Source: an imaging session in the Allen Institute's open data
# Three somatostatin cells warm to a repeated picture over twenty seconds, then cool

Most neurons in visual cortex answer a picture best when it first appears and less as it repeats. Three inhibitory cells in one mouse's primary visual cortex followed a different course. They answered the first flash of a picture weakly. As the same picture kept flashing, their responses roughly tripled on average, peaking 10 to 30 seconds in. After a minute they had fallen to about half of that peak.

This slow arc was visible because the mouse was impatient. Each premature lick postponed the next change of picture, so single pictures repeated for up to two and a half minutes. The session held a second surprise at its end. A short film drove the same three cells several times harder than anything in the preceding hour.

## The cells and the experiment

Somatostatin (Sst) interneurons collect excitation from nearby pyramidal cells and return inhibition, largely onto pyramidal dendrites. They are themselves inhibited by VIP interneurons, which they inhibit in turn. Their excitatory synapses start weak and strengthen during a train of spikes, so they supply delayed inhibition (Stachniak and colleagues, 2023). Experience also matters. In layer 4 of visual cortex, Sst cells become more active as a stimulus grows familiar over days (Hayden and colleagues, 2021). In layer 2/3, VIP cells are driven by novel images and suppressed by familiar ones (Garrett and colleagues, 2020). Those results predict that Sst cells should be fairly quiet on the first day with new pictures.

This session was such a first day. A five-month-old male mouse, already trained on other pictures, saw eight natural images it had never met. An image flashed for 250 ms every 750 ms, and the mouse earned water by licking when the image changed. A few flashes were left out. Five minutes of grey screen came before and after the hour-long task. A 30-second film then played ten times.

The mouse caught 56 of 77 scored changes, but it aborted 92% of all trials by licking early. It did tell the pictures apart: three to five and a half seconds after its last lick, it licked at 86% of changes and about 42% of repeats. The hour broke into 83 unbroken series of one image, with a median of 44 flashes and a maximum of 203. The mouse was running for 88% of that time.

The calcium indicator GCaMP6f reported the activity of Sst cells 275 µm below the surface, at about the depth of lower layer 2/3. Only three cells were measured, called A, B and C here. Fainter ones were visible, so these were probably among the most active. Signals are percentages of resting fluorescence. A response is the rise from just before a flash to 150–450 ms after its onset. Most of the resting light was background, so the percentages understate the true changes and are best compared within a cell.

## 1. Responses build up as a picture repeats

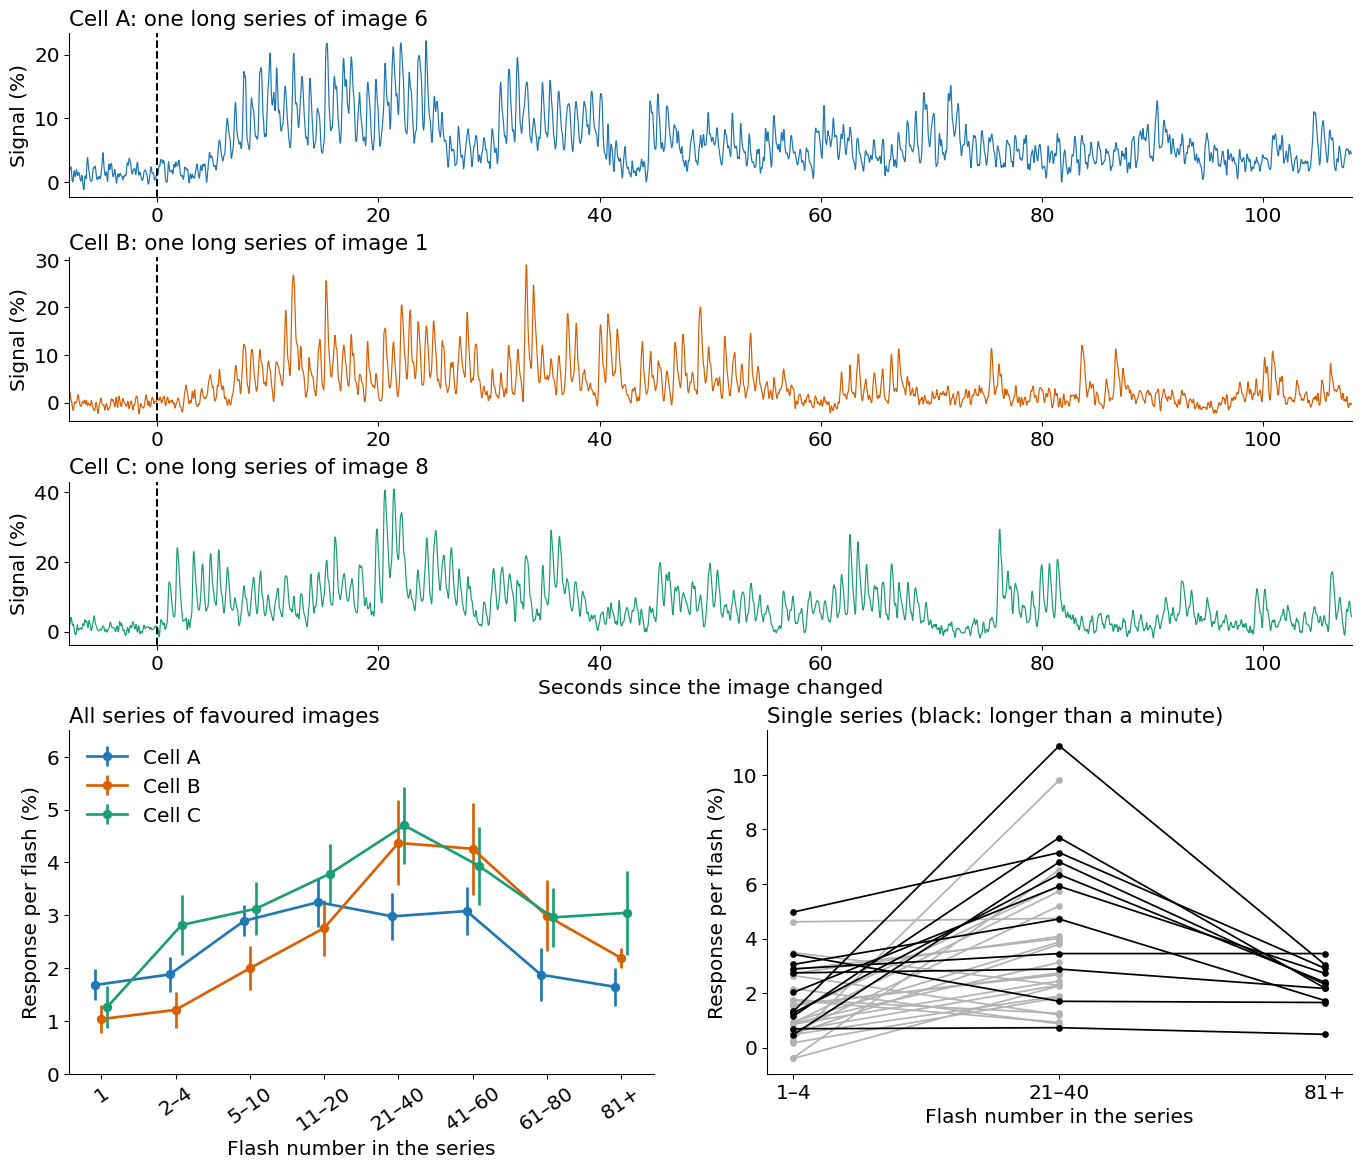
The upper traces show one clear example from each cell; the lower panels summarise the whole hour. For each cell's two favoured images, the first flash evoked a response of 1.3%. The first four flashes averaged 1.6%, and flashes 21 to 40 averaged 4.1%. The response grew in 28 of the 34 series that lasted long enough to compare (p < 0.001). Cell A levelled off within about ten flashes, having doubled. Cell B was slower and grew fivefold, from 0.9% over the first four flashes to 4.3%. Cell C went from 2.5% to 4.7%. Pooled over all eight images, favoured or not, responses still doubled.

The obvious rival explanation is behaviour. After a change the mouse usually stopped, drank and then set off again, and running is known to boost Sst responses to large stimuli (Dipoppa and colleagues, 2018). This does not account for the growth. Responses kept rising after flashes 6 to 10, when drinking was largely over, although that later rise belonged to cells B and C only. They also rose after eight of nine changes that brought no reward. Allowing for speed, pupil size, gaze, licking and brain movement left the gain nearly intact, at 2.4 percentage points instead of 2.5 (95% interval 1.6 to 3.3). Whether the growth is usual in a resting mouse is less clear. Of three series spent almost still, one saw cell B climb from nothing to 5.6%, while the other two showed little growth.

The built-up state may belong to the picture. Four times, a cell that was responding well to one favoured image was switched straight to its other favourite, and three times its response fell to 1.3% or less. Twice, a picture returned after only nine seconds away, and the cell started high, at 4.7% and 3.4%. These few cases hint at a memory for the particular image that outlasts a brief interruption. A single omitted flash did not erase it either.

Synaptic facilitation is the familiar explanation for late Sst recruitment, but it usually decays too quickly to explain twenty seconds of growth. One guess is that a fresh picture excites VIP cells, which hold the Sst cells down until their own response adapts. A slower strengthening of the active excitatory synapses would look the same. Calcium indicators also exaggerate increases in firing, so spike rates may have grown less than these numbers suggest. Growth is not the rule for all Sst cells: during ten seconds of a high-contrast stimulus, 32% grew more responsive and 68% less (Heintz and colleagues, 2022). Most VIP cells in that study grew more responsive, so they do not always adapt as the first guess requires.

## 2. After a minute, the responses fade again

Eleven series of favoured images ran beyond 80 flashes, or one minute. In these, the response averaged 2.2% over the first four flashes, reached 5.3% at flashes 21 to 40, and fell to 2.3% after the first minute. That was still more than twice the 0.9% evoked by the first flash. It declined in ten of the eleven (p = 0.002), though only slightly in the series that had never built up. The average fell by more than half in each cell.

The mouse's state changed little over this stretch. Its speed went from 19 to 21 cm/s, and its pupil narrowed by about 2%. The decline survived the same allowances for behaviour as the rise, though all eleven series began with a reward, whose slow after-effects cannot be excluded. The faint glow of Sst processes around the cells also rose and fell. It was only about a tenth of the cells' response, far too small to produce it, and may partly be their own light.

The cells therefore do not simply report how familiar a picture is, since that quantity only increases. Two opposing processes probably overlap: one that recruits the cells over 10 to 20 seconds, and a slower one, perhaps adaptation of the pyramidal cells that feed them. If so, their inhibition is weak when a picture arrives, strongest once it has persisted, and relaxed again when there is less excitation left to restrain.

## 3. Each cell has its own pictures, and the picture sets the timing

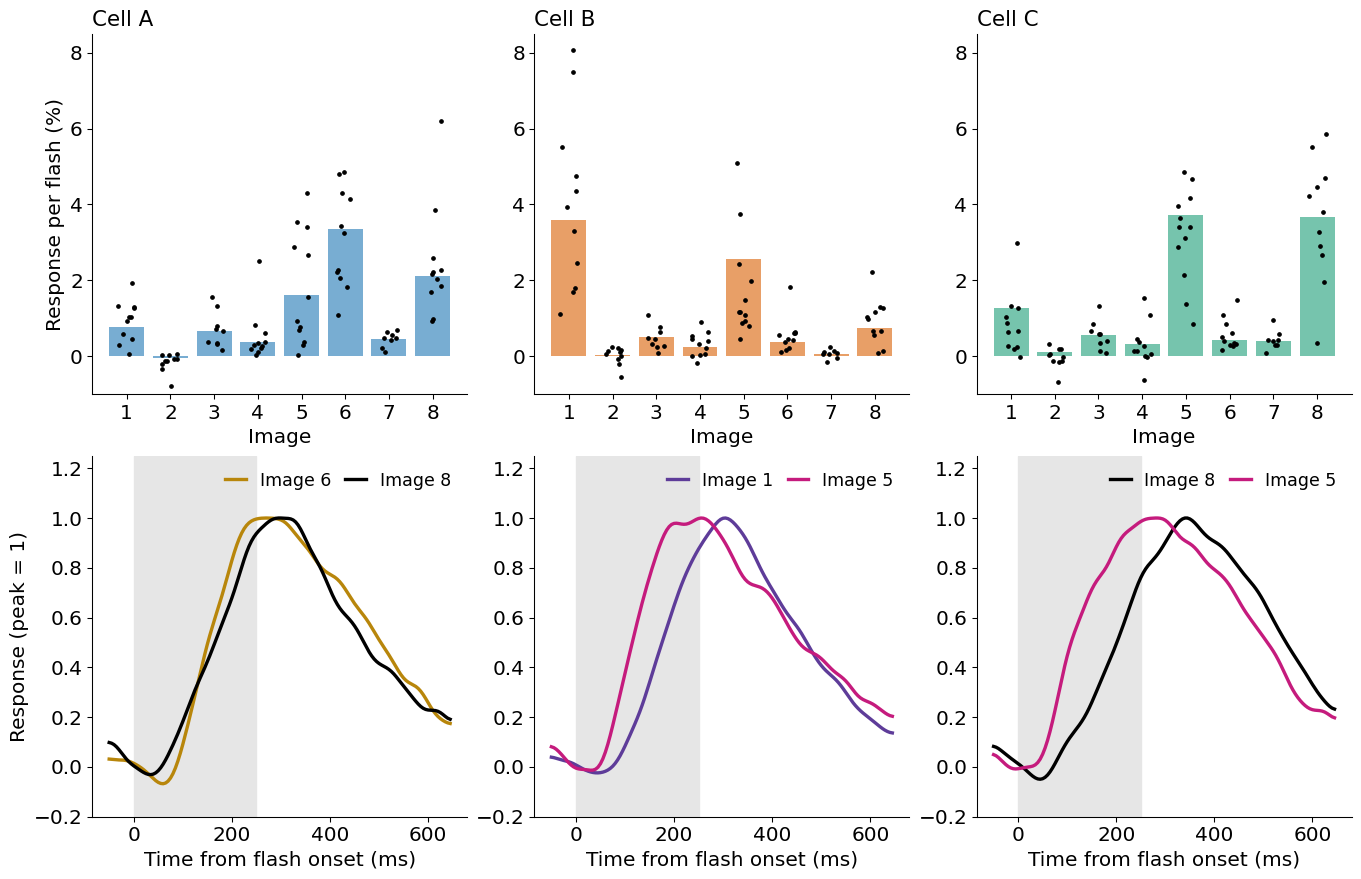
Sst cells are often described as pooling the activity around them, yet these three were selective. In the upper panels, bars are mean responses and dots are single series. Cell A favoured images 6 and 8, cell B images 1 and 5, and cell C images 5 and 8. The best two images supplied 58%, 75% and 70% of each cell's summed response, where an indifferent cell would give 25%. Preferences agreed between alternate series, with correlations of 0.90 to 0.99. Between cells they agreed much less, at 0.07 to 0.48. Four of the eight images evoked under 0.7% in every cell.

Timing depended strongly on the picture, as the lower panels show, with the flash shaded. Cell C reached half its peak 105 ms after the onset of image 5, but 200 ms after image 8, although the two responses were equally large. Both began within about 100 ms, so they differed mainly in how fast they rose. Cell B took 115 ms to reach half its peak for image 5 and 175 ms for image 1. Each of these times is good to about 10 to 15 ms. The cells had no fixed order: C led A by 40 ms for image 5 and trailed it by 35 ms for image 8.

A single cell whose two equally large responses reach half height 95 ms apart is unlikely to owe the difference to its own membrane or to the indicator. More probably, different pictures recruit different groups of pyramidal cells, some promptly and some only after activity has circulated through the network. Dendritic inhibition would then build early in the flash of one picture and near the end of another.

## 4. One cell changed its preference over the hour

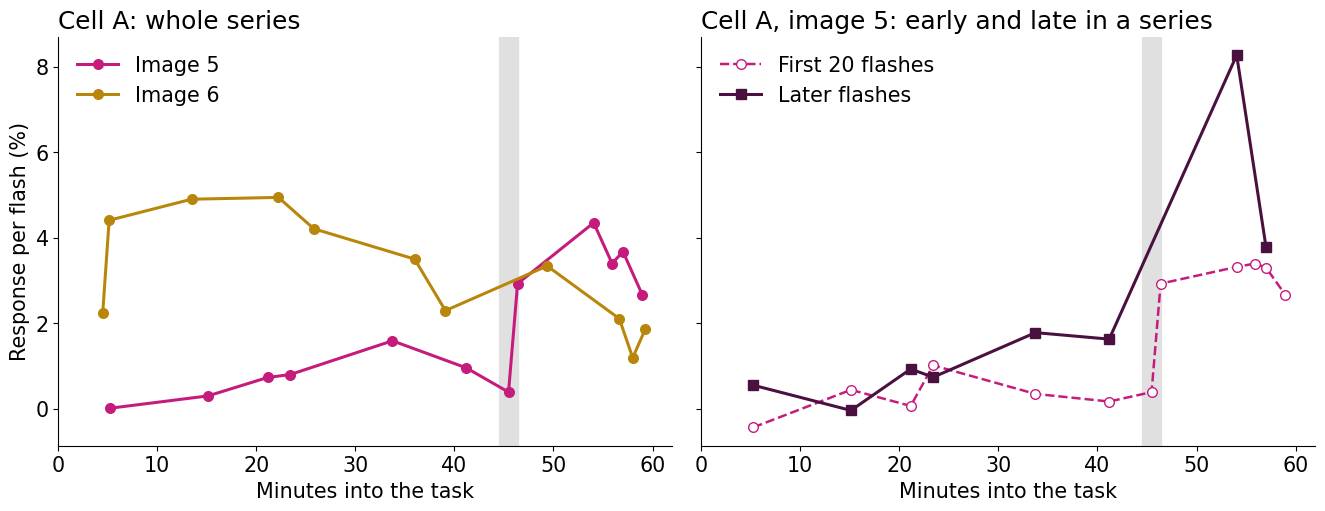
Each point here is the average of one series, or of part of one. Cell A began the hour indifferent to image 5 and ended it preferring that image to its old favourite, image 6. Its response to image 5 averaged 0.7% over the seven series before minute 46, and 3.4% over the five from then on. Its response to image 6 fell from 3.8% to 2.1%. Cells B and C showed no matching gain for image 5.

The change came in two stages, as the right panel shows. At first the cell answered image 5 only after many repeats. By minutes 34 and 41, flashes after the twentieth evoked 1.8% and 1.6%, while the first twenty still evoked almost nothing. From minute 46 the cell answered early in a series too, its response to the first twenty flashes stepping from 0.3% to 3.1%. The highest point in the panel rests on only five flashes.

That step came at the end of an unusual episode, shaded in the figure. For nearly two minutes the pupil was about 23% wider than before, and for some 80 seconds the mouse almost stopped licking. But the episode cannot have started the change. Image 5 was already gaining, and the response to image 6 had slid from 4.9% at minute 22 to 2.3% at minute 39.

A slow reweighting of the cell's inputs is one guess, though this is one reversal in one cell, noticed after the fact. Cell A's resting brightness above background rose by about 60% over the session, perhaps from a drift in focus. That could enlarge all its responses, but would not readily reverse their order. Small shifts of gaze explained only a little of the step. Lesser drifts occurred elsewhere: cell A gained for two other images, and cell B's response to image 8 grew from 0.6% before minute 46 to 1.5% afterwards.

Evidence for general learning across the hour was weaker. Over its first twenty flashes, the very first series of a favoured image evoked 0.8%, against 3.0% in later series, as early familiarisation would predict. However, the mouse was nearly still during half of those first encounters, and later series showed no steady climb.

## 5. The cells say little about the task

The flash that mattered most to the mouse, the changed one, was among the least effective for these cells. Its response did not differ detectably between rewarded and unrewarded changes (p > 0.2 in each cell), though only two to eight unrewarded changes per cell brought a favoured image. Repeated flashes of a favoured image evoked 3.1% whether or not they provoked a premature lick.

When a flash was omitted, as happened 146 times, no cell filled the gap. Fluorescence just went on decaying. No image measurably suppressed any cell either, though suppression would be hard to see in cells with so little resting activity.

These cells seem to depend on visual excitation and its recent history, and carried no clear signal of choice or reward. Their weakness just after a change could still be useful, because it would leave pyramidal dendrites free to respond at that moment. That benefit is an inference, as no pyramidal cells were recorded.

## 6. A film reveals how little of their range the task used

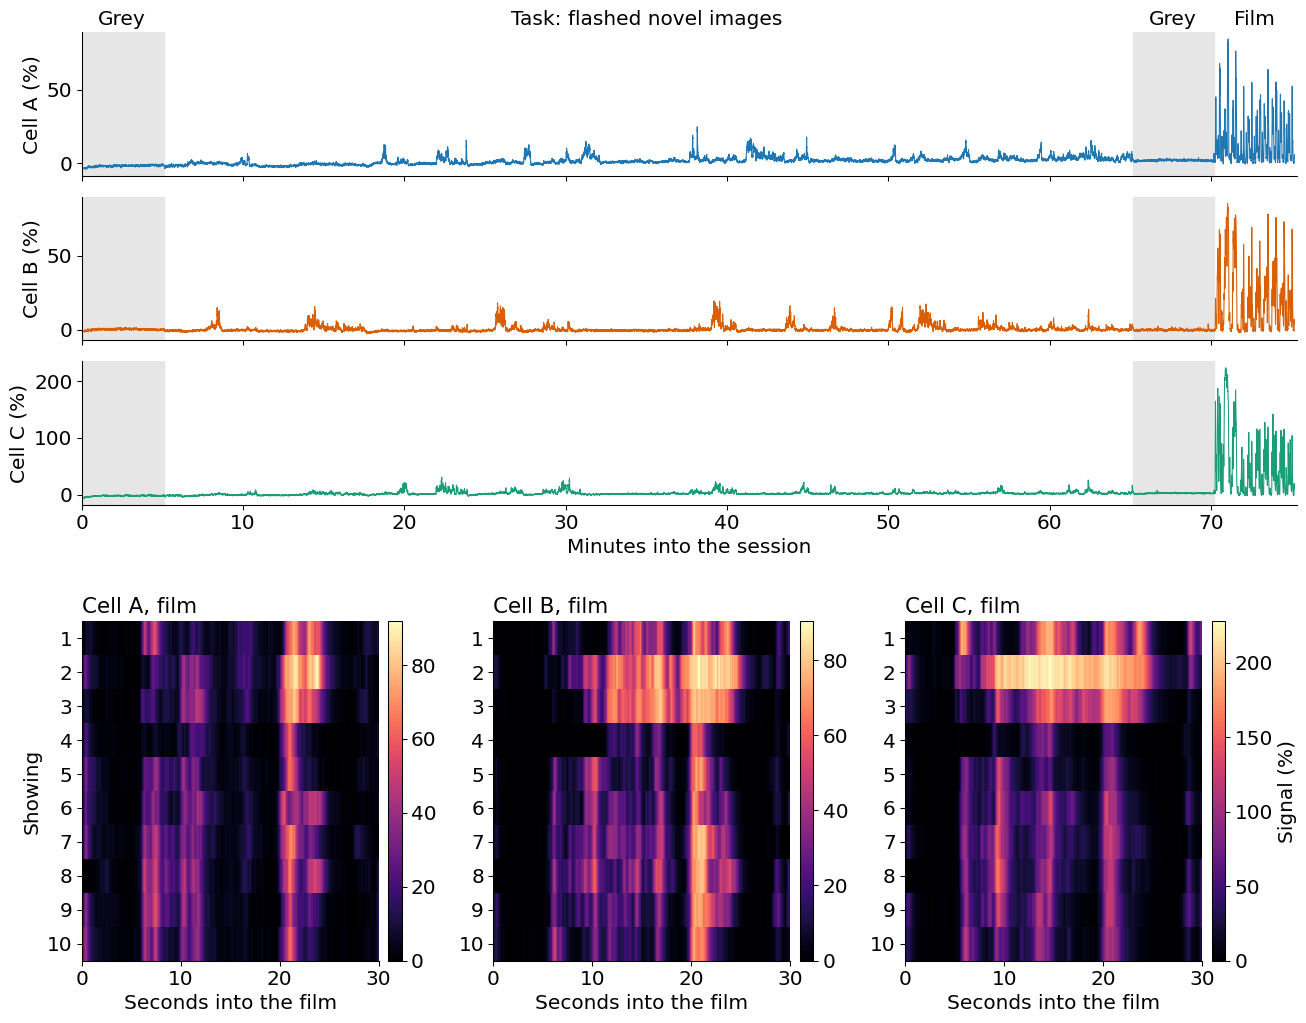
During ten minutes of grey screen the cells gave almost no calcium transients, even though the mouse ran for more than 95% of that time. Running has been reported to raise Sst activity in front of a grey screen (Dipoppa and colleagues, 2018). Here it produced no appreciable bursts, although slow, steady firing would have gone unseen.

About six seconds into the film, all three cells were strongly active. Their mean signals over the whole film were 14%, 19% and 48%. That is three to seven times their mean level during flashes 21 to 40 of their favoured images. Their strongest single seconds reached 84%, 86% and 223%, compared with 25%, 20% and 31% in the entire task. Cell C spent 47% of the film above its task maximum.

The activity followed the film's content. Single showings resembled one another with correlations of 0.71 to 0.77, whereas showings shifted randomly in time never exceeded 0.26. All three cells fell quiet between seconds 2 and 5 and surged near second 21. Arousal is an unlikely source of the jump. The mouse ran more slowly during the film than during the quiet grey period just before it, 24 against 31 cm/s, and its pupil was only 6% wider.

The film was not equally effective each time. All three cells peaked on the second showing, when cell C stayed above 150% for 15 seconds. All three were weakest on the fourth, then settled at a moderate level. Cell C averaged 67%, 127%, 69% and 14% over the first four showings, and 25% to 38% afterwards. This resembles the rise and fall seen with pictures, but it happened only once and behaviour was changing too. The mouse stood still through the start of the fourth showing, when the usual early response nearly vanished. Yet in the middle of the film, faster running went with weaker activity.

Continuous motion probably keeps pyramidal cells firing in the long trains that facilitating synapses favour, while a quarter-second flash ends too soon. The film was also probably familiar from earlier imaging days. This session cannot separate motion, duration, familiarity and release from the task. It does show that the small responses to pictures were far below what the cells, and their indicator, could produce.

## 7. Two neighbouring cells fluctuate together when both are driven

Cells B and C were neighbours, roughly 90 µm apart, while A lay 250 to 340 µm from them. For the three images that drove both neighbours to some degree, their flash-to-flash fluctuations were correlated at 0.24 to 0.29, after allowing for slow trends and behaviour. Chance was within about ±0.1. Allowing for the surrounding glow reduced the coupling to about 0.2. For the other five images the correlation was between −0.05 and 0.09, but those responses were so small that measurement noise would hide any coupling. Cell A stayed largely independent, never exceeding 0.14 with either neighbour. Even for image 8, which both A and C favoured, their correlation was only 0.07.

During the film all three varied together. Their departures from the average film response were correlated at 0.52 to 0.82, or 0.31 to 0.50 over the steadier last six showings. B and C were again the closest pair. These film fluctuations are slower and stand further above the noise, so part of the increase may reflect easier measurement.

The simplest account is that nearby Sst cells share some of their pyramidal inputs, and fluctuate together when those inputs are active. Three pairs cannot establish a rule about distance.

## What the session suggests

In this mouse, on its first day with new pictures, the activity of three Sst cells was modest, specific to the image and slow to build, and it partly faded again. The same cells could also be recruited strongly and together by a film. A task that changed pictures every five to ten flashes would have seen them reach about two thirds of their peak, and would have missed both the summit and the decline. Whether the arc is common among Sst cells, and whether it speeds up once the pictures are familiar, are questions that three cells on one day leave open.

